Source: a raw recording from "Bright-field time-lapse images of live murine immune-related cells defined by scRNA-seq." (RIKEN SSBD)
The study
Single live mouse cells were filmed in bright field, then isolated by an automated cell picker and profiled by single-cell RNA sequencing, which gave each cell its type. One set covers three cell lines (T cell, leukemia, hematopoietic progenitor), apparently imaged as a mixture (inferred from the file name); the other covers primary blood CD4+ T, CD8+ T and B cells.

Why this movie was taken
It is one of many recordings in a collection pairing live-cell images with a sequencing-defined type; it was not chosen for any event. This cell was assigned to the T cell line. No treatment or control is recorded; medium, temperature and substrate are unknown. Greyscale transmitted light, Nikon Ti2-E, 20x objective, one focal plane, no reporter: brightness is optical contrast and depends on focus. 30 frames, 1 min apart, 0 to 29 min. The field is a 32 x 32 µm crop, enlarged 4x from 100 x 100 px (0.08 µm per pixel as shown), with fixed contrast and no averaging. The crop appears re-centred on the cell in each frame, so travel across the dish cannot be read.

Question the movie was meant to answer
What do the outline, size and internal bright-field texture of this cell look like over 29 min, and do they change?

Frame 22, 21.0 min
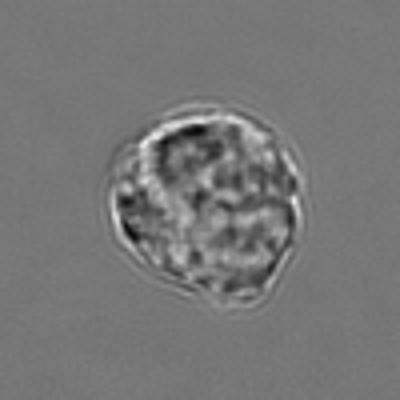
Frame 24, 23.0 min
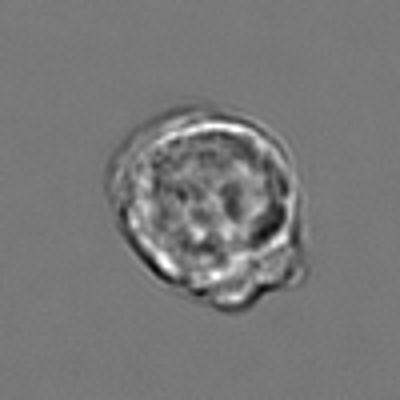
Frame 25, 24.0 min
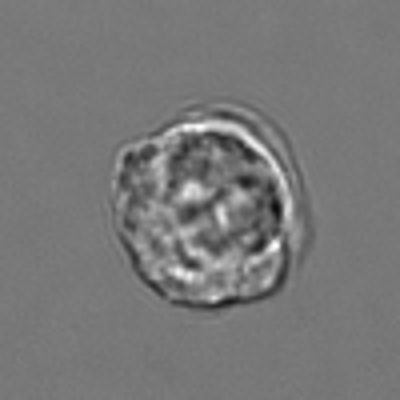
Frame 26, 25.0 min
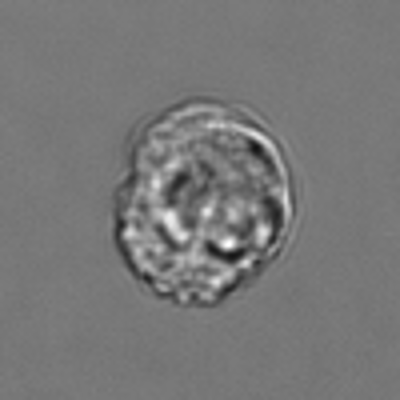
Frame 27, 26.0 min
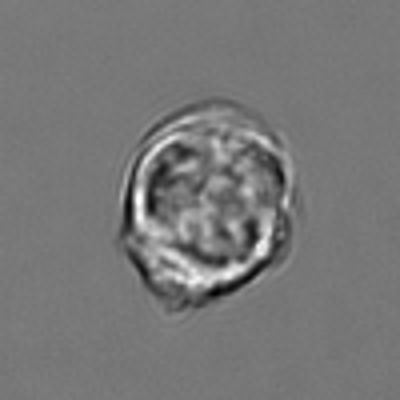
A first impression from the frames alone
A nucleus-sized round inner body stays recognisable for about 8 min and changes position inside a changing outer outline. Seen: at 21 min a dark-textured, partly bounded region appears under the upper dome. From 22-23 min a rounder inner body, roughly 10-12 µm across, is marked off by a bright line. It touches one flank at 23-24 min, is nearly central at 26 min, lies away from the lower lobe at 27 min, and fills one half at 29 min as a 9-10 µm outline. The notes read these as successive fringes, retained cortex or defocus. Taken together, one body being displaced inside a loose periphery fits as well. Inference: it may be the nucleus with tightly packed cytoplasm, which would mean blebbing pushes the nucleus around within a minute; or a contracted cortical shell left inside detached membrane. The fine-textured dome at 6 and 15 min could be the same body seen earlier. The dark border from 22 to 28 min weakens the case, because tilt or height change can create an inner bright line.

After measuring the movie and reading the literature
Inner arcs seen; moving body not shown
In one lumpy mouse T-line cell, curved bright lines inside the outline are real in the last 8 minutes, but similar circles can be fitted in 16 of the 21 earlier frames, so a single nucleus-sized body being pushed around is not shown and the cause of the lines is untested.

The tests this claim needs most, a focus series and a DNA label, cannot be run on these data, and the tests that can be run do not support one tracked body.

One suspended T-line cell, about 16 um across, changes shape each minute with pale lobes resembling blebs. The first reader proposed one nucleus-sized body moving inside it from 21 to 29 min.

Seen: curved bright lines do mark off a rounded region, best at 23, 26 and 29 min, where circles of radius 5.36, 5.60 and 5.36 um fit. Circles beat scrambled texture in 8 of 8 frames at 22-29 min, but also in 16 of 21 earlier frames, and scores do not differ (p=0.18). Such arcs are therefore a common feature of this cell, not an event of the last 8 min.

Constancy fails as a general claim: radii range from 3.7 to 5.6 um, with 4 of 8 near 5.4 um. In the three best frames, picked for score, size is steady; the centre moves about 0.3 um, then 1.8 um, relative to an outline that itself changes. Inner texture links 0 of 7 successive pairs above a between-cell null, a weak test at 1 min sampling.

Cause is untested. The border turns dark when the ring becomes conspicuous (p=9e-5), and one of three sister T-line cells, plate15_87, pairs a dark border with a bright band 1.3 um inside (rho=-0.68). But in the main cell that pairing appears around the fitted circle in only 2 of 8 frames, is reversed at 23 and 29 min, and the gap varies from 1 to 4-5 um. A simple focus fringe is thus not enough. I put edge optics with overlapping lobes at 45%, an off-centre nucleus at 35%, a cortical shell or bleb neck at 10% and unrelated arcs at 10%.

None of the five other movies clearly shows a displaced body, though that count was by eye. Enlargement from 0.32 um pixels could not create 10 um arcs; re-centring means only motion relative to the outline is readable.

The record says nothing about this and no paper was found. The nearest opened work, PMC4522647, shows a large bleb that generally excludes the nucleus in confined melanoma cells; T-cell blebs in PMC7028084 turn over in under a minute. If the nuclear reading held, it would be an expected outcome in one cell. I score it low.

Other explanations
1. Off-centre nucleus shifting as the periphery changes, about 35%. For: 10.7-11.2 um across at 23, 26 and 29 min in a cell of about 200 um2; r 5.1 um off-centre circle also at 15 min, beside granular material; uneven gap. Against: only 4 of 8 radii agree, 0 of 7 texture pairs above null, shift in 1 of 2 best intervals, no label. 
2. Contracted cortical shell or bleb neck, about 10%. For: pale caps at 15 and 27 min. Against: T-cell blebs last tens of seconds (about 19 s out, 32 s back; PMC7028084); granules lie outside the line at 27 and 29 min; no actin label.
3. No single structure, unrelated organelle and surface arcs joined by the search, about 10%. For: 3.4-4.6 um fits at several times. Against: near-complete ring at 23 min (97% of arc).
Pure random texture is rejected for the arcs.

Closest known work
Nearest opened: PMC4522647 (passages): non-adherent, confined melanoma cells form one very large bleb that generally excludes the nucleus, with a thin neck and a dense cortical band on the body. Same: round body beside a large lobe. Differs: human, confined, labelled, stable bleb. 
PMC7028084 (opened, passages): Arp3-depleted primary T cells bleb in bright field, about 19 s expansion and 32 s retraction; no nuclear displacement in the passages read; control cells did not bleb. 
PMC9337749 (opened, word search): nucleus returned only as a confinement sensor. PMC6391022 and PMC7817837 (opened, word search, no match for nucleus). PMC12148041 not opened (abstract). 
Left as new if the nuclear reading were true: only minute-scale shifting of the nucleus in an unconfined blebbing T-line cell; nothing is established here.

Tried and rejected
Free circle search with loose placement locked on 3-4 um patches. Search needing only 40% of arc inside fitted outer rims. Stricter version with 4 scrambles per frame left 24, 25, 27 and 28 min looking like null; with 60 per frame they pass, so that earlier reading was withdrawn, but 16 of 21 earlier frames pass too. plate7_68 and plate2_62 score above 2.2 by fitting their rims: they show the search finds a clear ring, but are not negatives. Rotation-matched texture tracking did not exceed null and has no positive control. Simple concentric fringe for all frames rejected. 
Data handling: frames are 0.32 um raw pixels enlarged 4x by bicubic, so the 1 um gap is about 3 raw pixels; enlargement softens lines but cannot make arcs spanning 10 um. No averaging. Re-centring on the cell moves the crop, so positions are relative to the outline only and displacement could be partly outline change. A single focal plane cannot separate overlap from inside. 
"Not real" here means the titled single displaced body is not established, not that it is disproved; "artefact" was dropped because the optical test fails in most frames.

